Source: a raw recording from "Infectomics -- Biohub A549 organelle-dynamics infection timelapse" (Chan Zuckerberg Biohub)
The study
Live human A549 lung adenocarcinoma cells carrying a fluorescent organelle reporter are imaged in 3D over time on Mantis, a label-free and light-sheet microscope, when uninfected, Zika-infected or Dengue-infected (MOI 5), to follow organelles during infection.

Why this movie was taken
It is one of 12 uninfected control fields for this marker (wells B1 and B4; this is B4), with no virus or vehicle added. Nobody selected it for an event. Top panel: fluorescence, green = G3BP1 (cytosolic; gathers in stress granules), magenta = mCherry viral infection sensor. From general knowledge, not the record, such sensors are anchored in the endoplasmic reticulum and move into the nucleus once the viral protease cuts them. Bottom panel: label-free phase of the same field, one plane. 22 frames, 27.8 min apart, from 5 h to 14.73 h after the plate's other wells were infected (the start time is the archive's value); 0.190 µm per pixel. Fluorescence is a projection that may not span the cells' whole depth, shown at gamma 0.7 with fixed contrast; the brightest parts can saturate. Bleaching, drift and focus are uncorrected. Fields of one well may overlap.

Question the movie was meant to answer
Without virus, how are G3BP1 and the sensor distributed, and do they, or the cells' shape, position and number, change over about 10 h?

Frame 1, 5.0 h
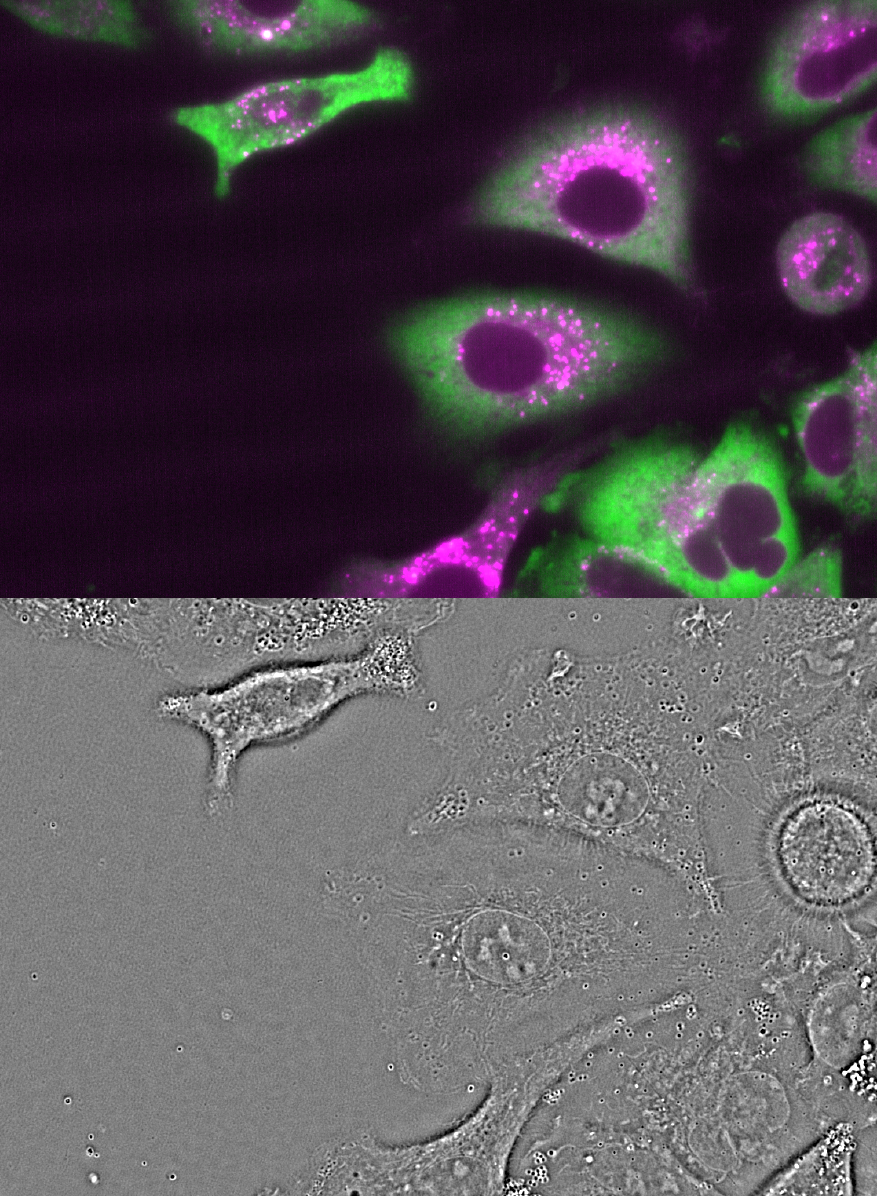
These A549 lung epithelial cells are uninfected and look unstressed, spread at the edge of an open area. G3BP1 is an RNA-binding protein that normally stays dispersed in the cytosol; when translation stalls, it condenses with untranslated mRNA into stress granules. Here it is diffuse and excluded from nuclei, with no clear granule-filled cell, although one small bright spot lies beside a lobed nucleus. Its level differs between cells, and the cell at the lower edge has almost none, probably reflecting uneven reporter expression.

The infection sensor should stay outside the nucleus without viral protease, and nuclei are indeed dim. Much of it sits in perinuclear puncta rather than an even ER network; these may be lysosomes, where mCherry resists degradation, or aggregates, but no organelle marker settles this.

The culture is cycling: the rounded cell at the right is held by radiating retraction fibres, and a bar excluding G3BP1 crosses its middle, consistent with a metaphase plate seen edge-on. A neighbour below carries one large nuclear lobe and several smaller ones, probably left by an earlier faulty division. The spread cells show intact nuclear outlines and nucleoli. This field tests whether such baseline behaviour alone changes either reporter over ten hours.

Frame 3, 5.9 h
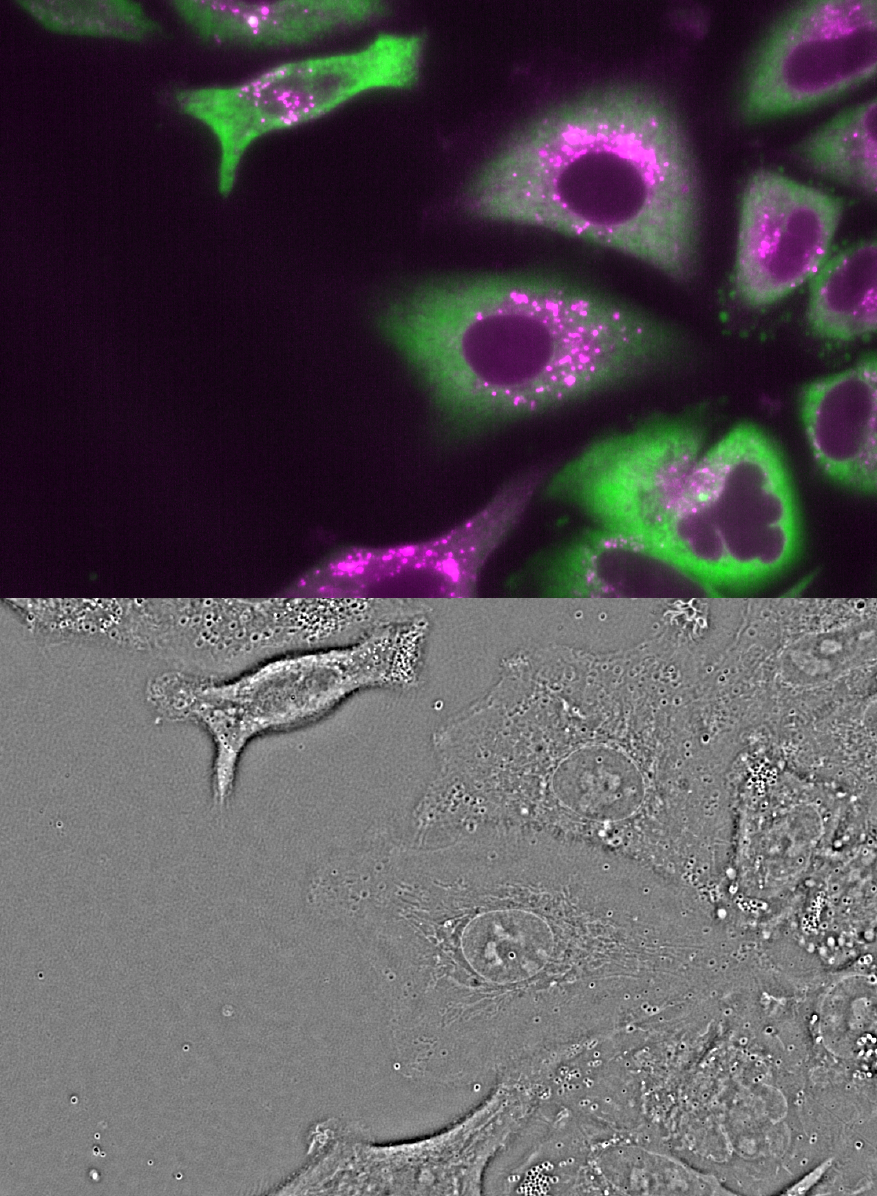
The rounded cell has completed mitosis, confirming the metaphase reading. Within one 28-minute step its chromosomes separated and cytokinesis produced two angular daughters, still compact and strongly refractile. By 5.9 h both are flattening and each has a nuclear outline again excluding G3BP1, so the nuclear envelope and its transport barrier have probably re-formed. Sensor puncta are present in both sisters and cluster beside the nucleus in the better-seen one. Small G3BP1-containing dots around the daughters lie at their spreading margins, so they are more likely blebs or membrane remnants than stress granules.

The daughters' nuclei look somewhat richer in sensor than those of the spread cells. Without virus, this could be sensor trapped as the envelope closed, or out-of-focus signal from thicker cells.

The lobes of the multilobed nucleus now look joined, suggesting one deformable nucleus. The lone G3BP1 spot beside it persists without multiplying, arguing against a spreading stress response. The low-G3BP1 cell is advancing into open space.

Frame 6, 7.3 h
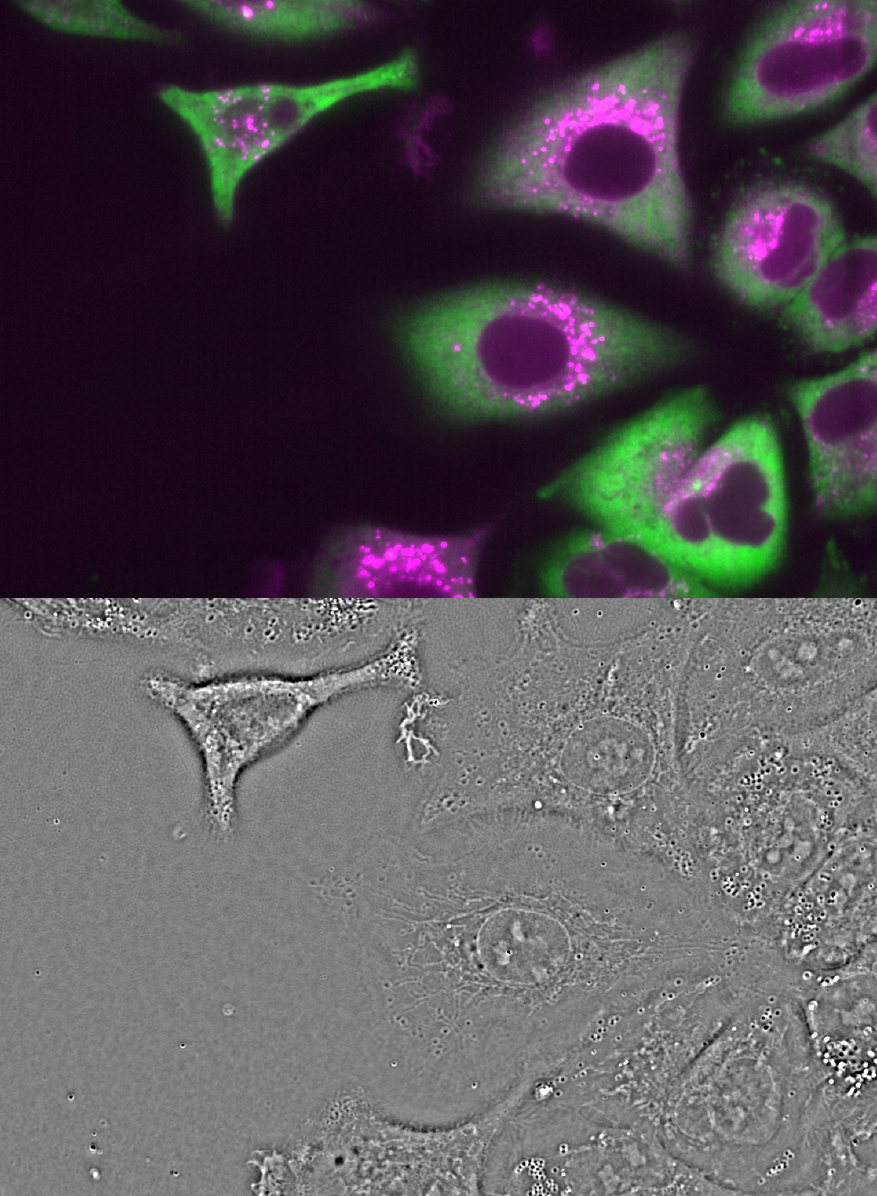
The daughters are re-entering interphase: they flatten mostly within the first half hour, and by 7.3 h the better-seen one is broad, with several nucleoli and an indented nucleus. Its sensor puncta stay gathered on the side facing away from its sister, probably around the re-established microtubule-organising centre. Its nuclear sensor has not settled: it remains about twice that of the large spread cell, as at 5.9 h. G3BP1 signal over the same nucleus is also about twice as high, although G3BP1 should be excluded, so out-of-focus light from a thicker cell explains the excess better than protease cleavage or sensor trapped at mitosis. G3BP1 dots remain outside its main body, supporting membrane fragments or marginal blebs rather than stress granules.

The cells at the open edge are remodelling their adhesions. The spindly cell turns three-pronged as its third process broadens and its wide end narrows to a tail. The low-G3BP1 cell draws in its long tail and flattens, so its advance is not steady. In the central cell, puncta keep their place behind the nucleus, opposite the open space, so this polarity is stable here.

The multilobed nucleus keeps changing shape, beside the same single G3BP1 spot. Elsewhere G3BP1 stays diffuse, with no sign of a stress-granule response.

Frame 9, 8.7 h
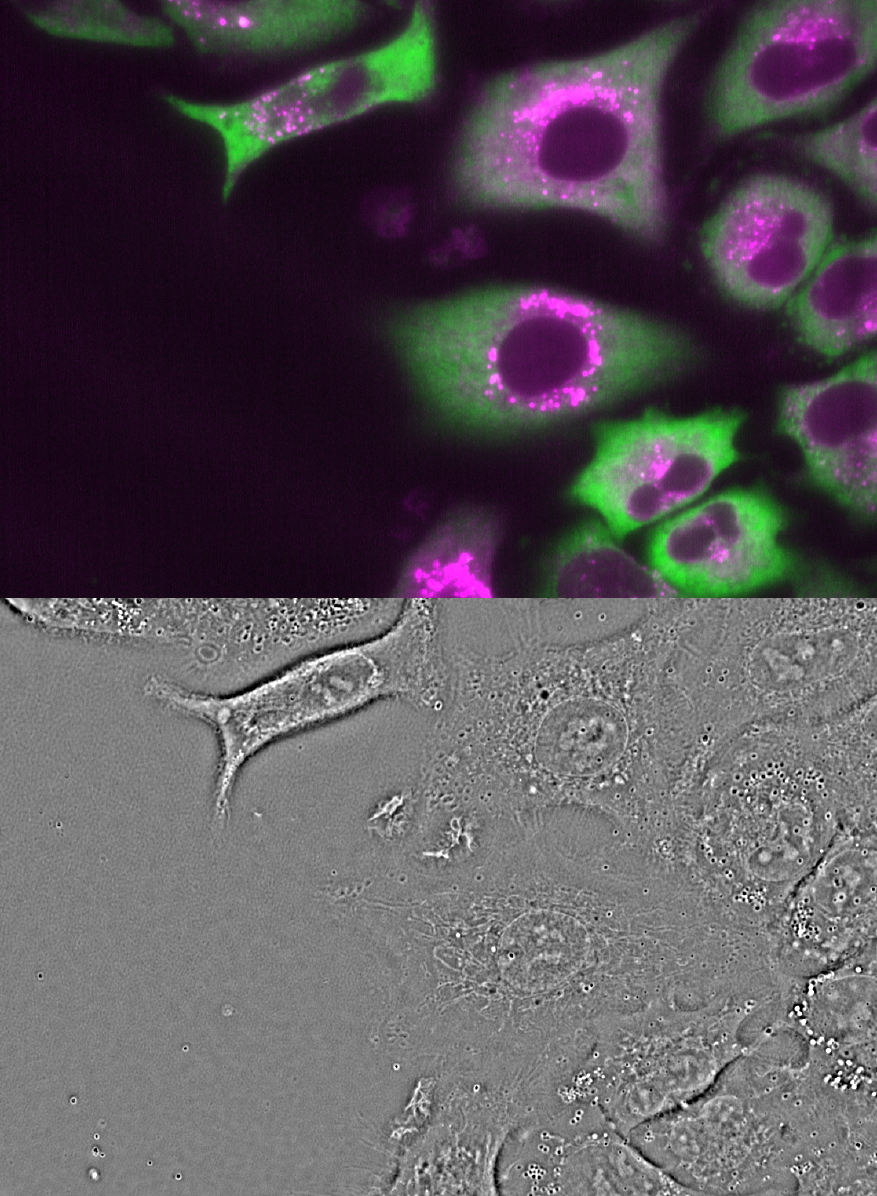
The cell with the multilobed nucleus divides, so its abnormal nucleus did not stop it cycling. It is still spread at 7.8 h; by 8.2 h it has rounded up on G3BP1-containing retraction fibres. G3BP1 now fills the cell except for one ragged central plate, so the envelope has broken down and the lobes' chromosomes have probably gathered on a single spindle. Sensor puncta lie on both sides of the plate, more on one, and both daughters receive some. By 8.7 h two daughters are spreading, each with at least two nuclear profiles, perhaps from uneven envelope re-formation or chromosome missegregation. The lone G3BP1 spot, bright at 7.8 h, is gone at 8.2 h and not clearly distinguishable at 8.7 h; a condensate could dissolve in mitosis, though the spot may have left focus as the cell rounded.

The central cell's puncta spread from behind the nucleus to encircle it closely, though most still lie on the far side, so their polarity loosens rather than disappears. The spindly cell broadens its former tail, with the nucleus following, suggesting reversed polarity. Nuclear sensor stays low in the spread cells.

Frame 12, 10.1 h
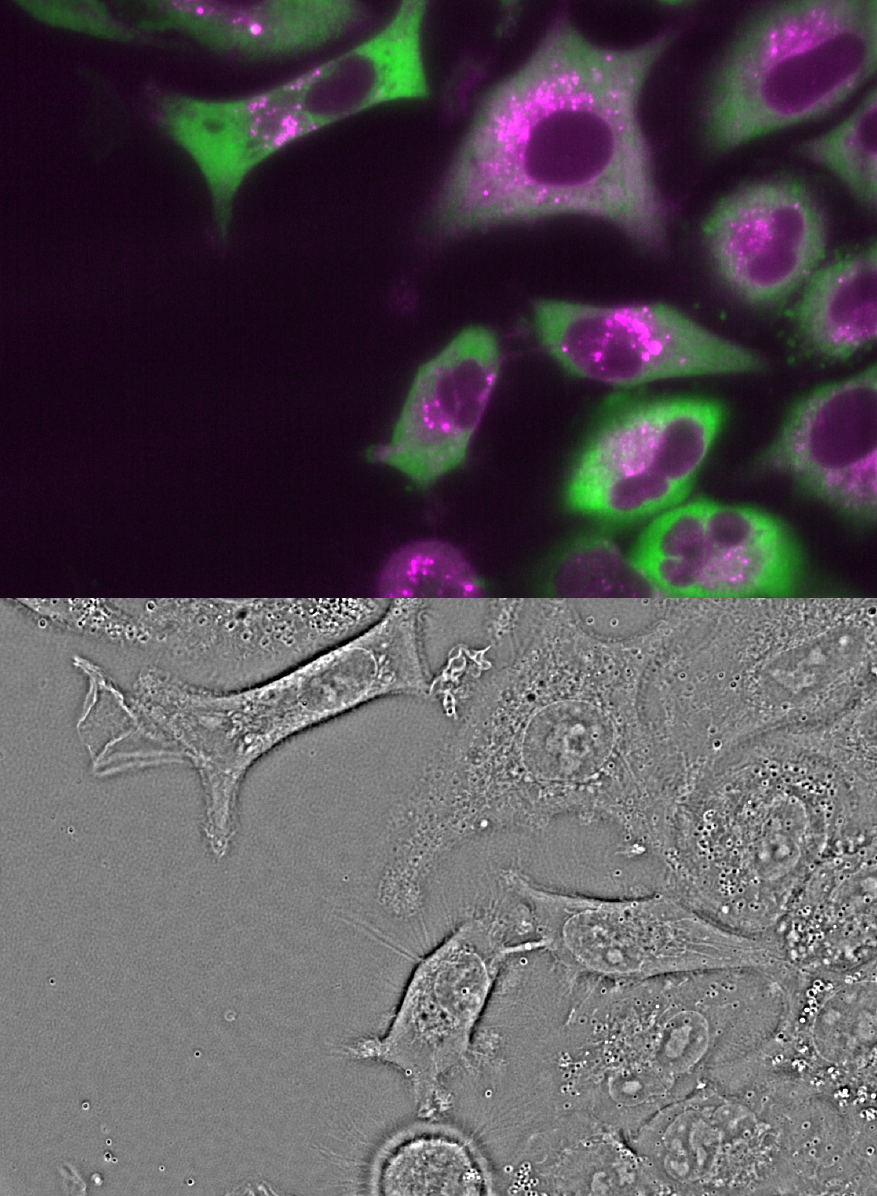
The central cell divides, so the encircling of its nucleus by sensor puncta at 8.7 h was probably part of preparation for mitosis. By 9.2 h it has retracted onto fibres without fully rounding, and G3BP1 surrounds a ragged chromosome region with no nuclear outline. Two daughters appear by 9.6 h. By 10.1 h they are spreading with re-formed nuclei, still joined by a thin strand, probably the intercellular bridge. The daughter away from the open space inherits more puncta, about two and a half times the area in its sister. Its nucleus looks rich in sensor, the sister's only slightly so. G3BP1 signal over both nuclei is raised too, which points to out-of-focus light from compact, thick cells rather than sensor inside the nucleus.

The low-G3BP1 cell retracts and rounds up, probably entering mitosis, though no chromosome plate is visible. The earlier lobed daughters flatten but keep lobed nuclei, so the defect passes on.

The spindly cell spreads its end facing the open space: G3BP1-filled cytoplasm widens into a fan, with a ruffled tip at 9.6 h. This is the end opposite the re-broadened tail, so the cell has no settled polarity. The large folded sheet beside it at 10.1 h carries almost no G3BP1 and is probably drifting material, not a lamellipodium. G3BP1 shows no stress-granule response.

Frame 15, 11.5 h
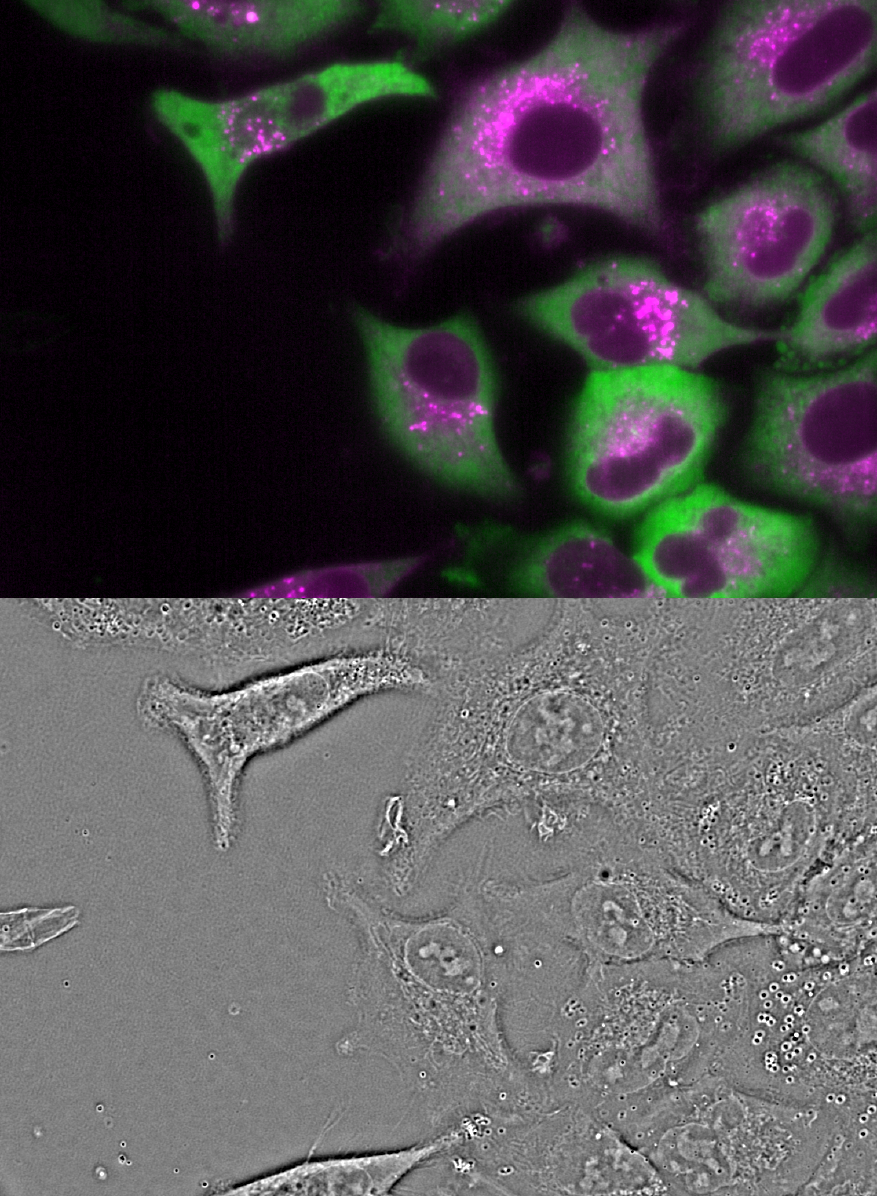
The central cell's daughters complete their return to interphase. They spread mostly between 10.1 and 10.6 h. The refractile bridge between them shortens to a bar and by 11.5 h only a small bright dot is left beside one daughter, so abscission has probably occurred and the dot may be a midbody remnant. Sensor puncta gather on one side of each nucleus, probably around the microtubule-organising centre. Sensor and G3BP1 signals over both nuclei fall together as the cells spread, as expected if the excess came from cell thickness.

One lobed daughter's two nuclear profiles become a single curved nucleus by 10.6 h, probably through reshaping of connected lobes, while its sister stays lobed. In the same daughter a compact G3BP1 spot emerges beside the nucleus at 10.6 h and is plain by 11.0 h, in the same juxtanuclear position as the mother's spot but dimmer. It holds no extra sensor. This looks like a structure that re-forms, or returns to focus, after division; its identity is unknown.

The low-G3BP1 cell re-spreads within 28 minutes, as after mitosis, but any sister lies outside the field.

The folded sheet has left the spindly cell by 10.6 h, and similar fragments float free, whereas the cell's own fan persists. It releases its far process by 11.5 h and compacts. Elsewhere G3BP1 remains diffuse.

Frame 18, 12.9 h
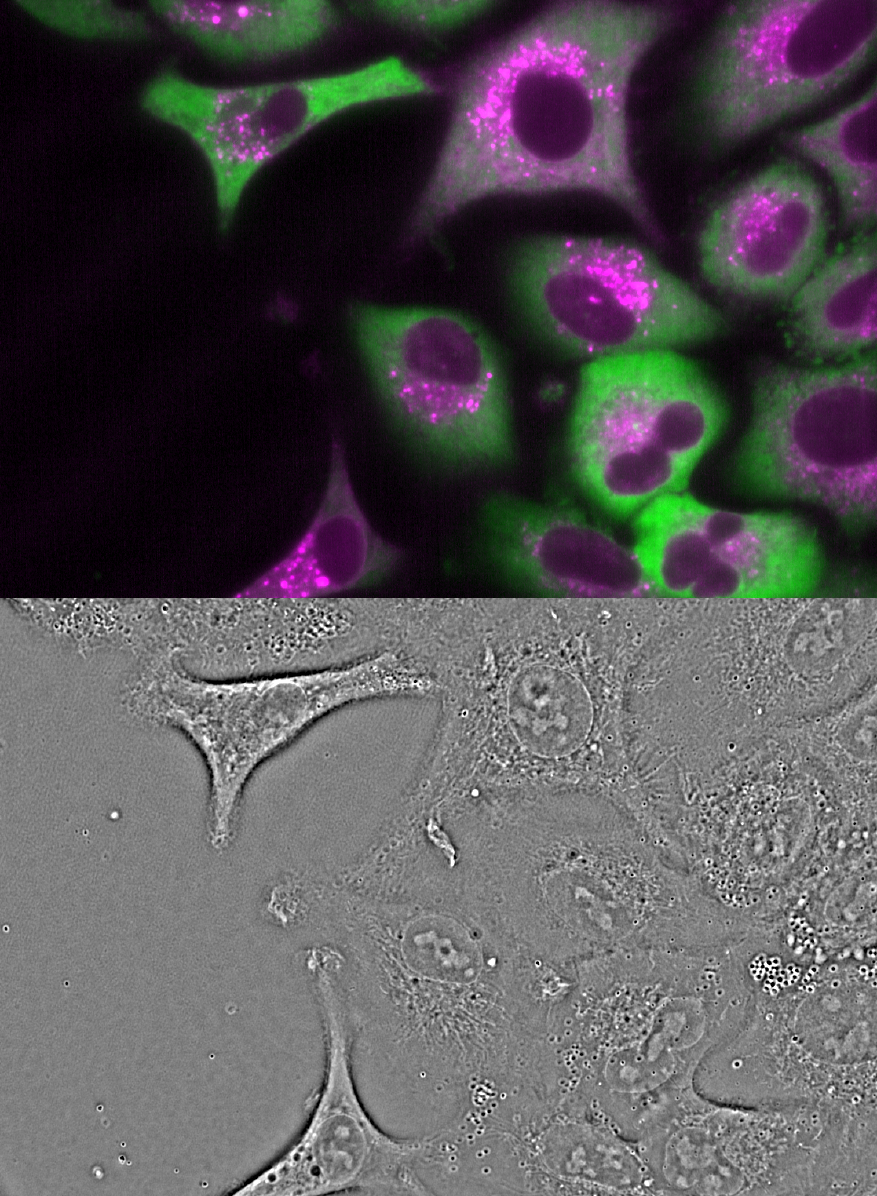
The low-G3BP1 cell at the lower edge is changing direction. A small side process appears by 11.9 h, lengthens most by 12.4 h and ends in a ruffled tip, while the older process shortens. The nucleus moves up towards the new process, leaving sensor puncta behind it. Probably, local actin growth and new adhesions pull the cell body while older attachments contract.

The central cell's daughters keep spreading. The one away from open space loses its tail, and thin lamellae close much of the gap between the sisters in phase. These are too thin to show clearly in fluorescence.

The curved nucleus in the lobed daughter narrows again, making two rounded profiles by 12.9 h, so its single outline was a passing shape. A narrow neck favours a deformable, connected nucleus. Its juxtanuclear G3BP1 spot persists, and by 12.9 h a fainter one stands out beside the sister's nucleus. One spot per cell, without further spots, argues against a stress response.

No new division is visible. G3BP1 is otherwise diffuse, and without virus the nuclei gain no obvious diffuse sensor; the bright spot over one nucleus probably lies above it or in a fold.

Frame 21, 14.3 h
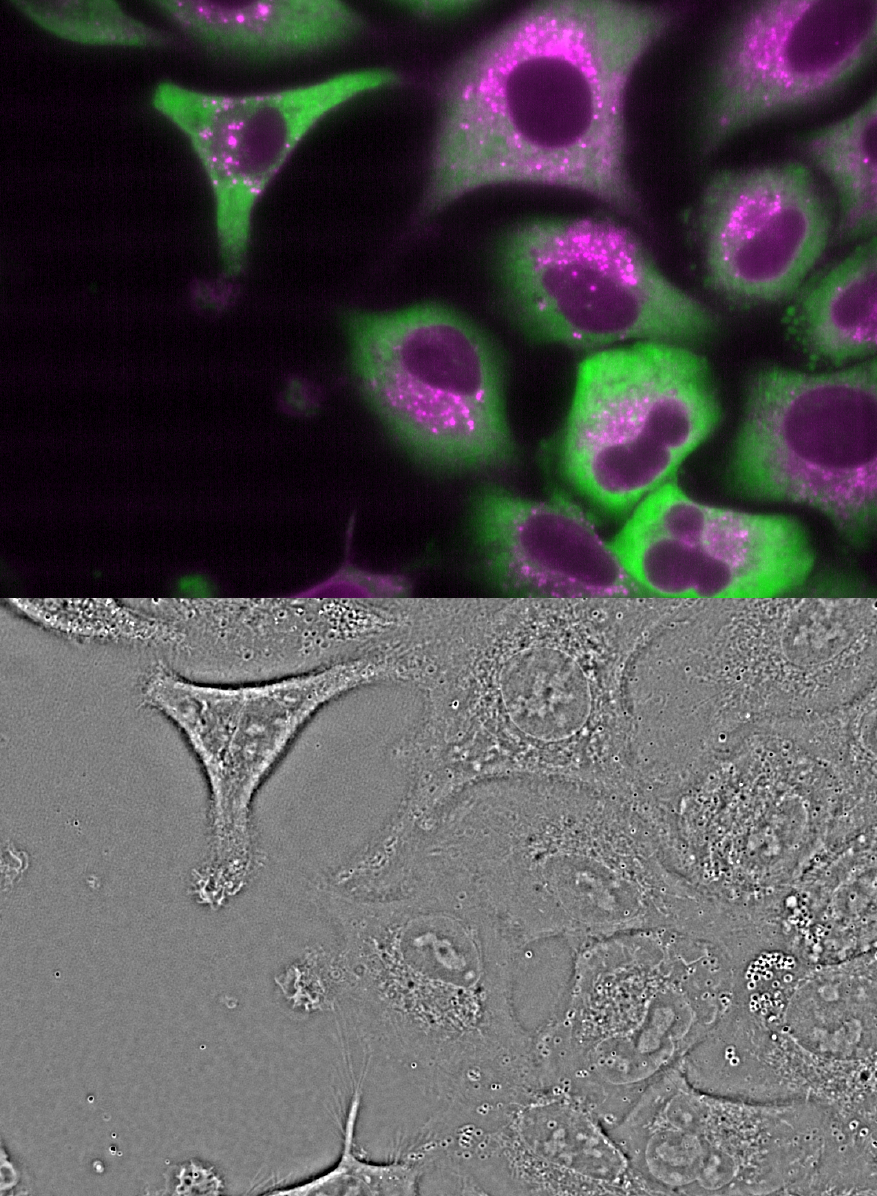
The low-G3BP1 cell at the lower edge pulls back. Its long process loses the ruffled tip by 13.3 h, thins to a filament by 13.8 h and has mostly collapsed by 14.3 h, leaving a fan of retraction fibres, while most of the nucleus leaves the field. Probably the front adhesions failed and actomyosin tension drew the cell body back. The spindly cell does the opposite: its process into the open space widens and gains a ruffled tip from 13.8 h. That suggests renewed protrusion, although folded drifting fragments can look similar.

In the lobed daughter, the two nuclear profiles rejoin by 13.8 h into one curved nucleus, strengthening the case for a continuous, deformable nucleus; its sister stays lobed. Each of these two cells still carries its single G3BP1 spot beside the nucleus.

The sensor spot over one daughter's nucleus becomes separate spots by 14.3 h, fitting mobile puncta above it or in a fold. Diffuse nuclear sensor shows no clear rise, and G3BP1 forms no multiple cytosolic granules of the kind a stress response gives.

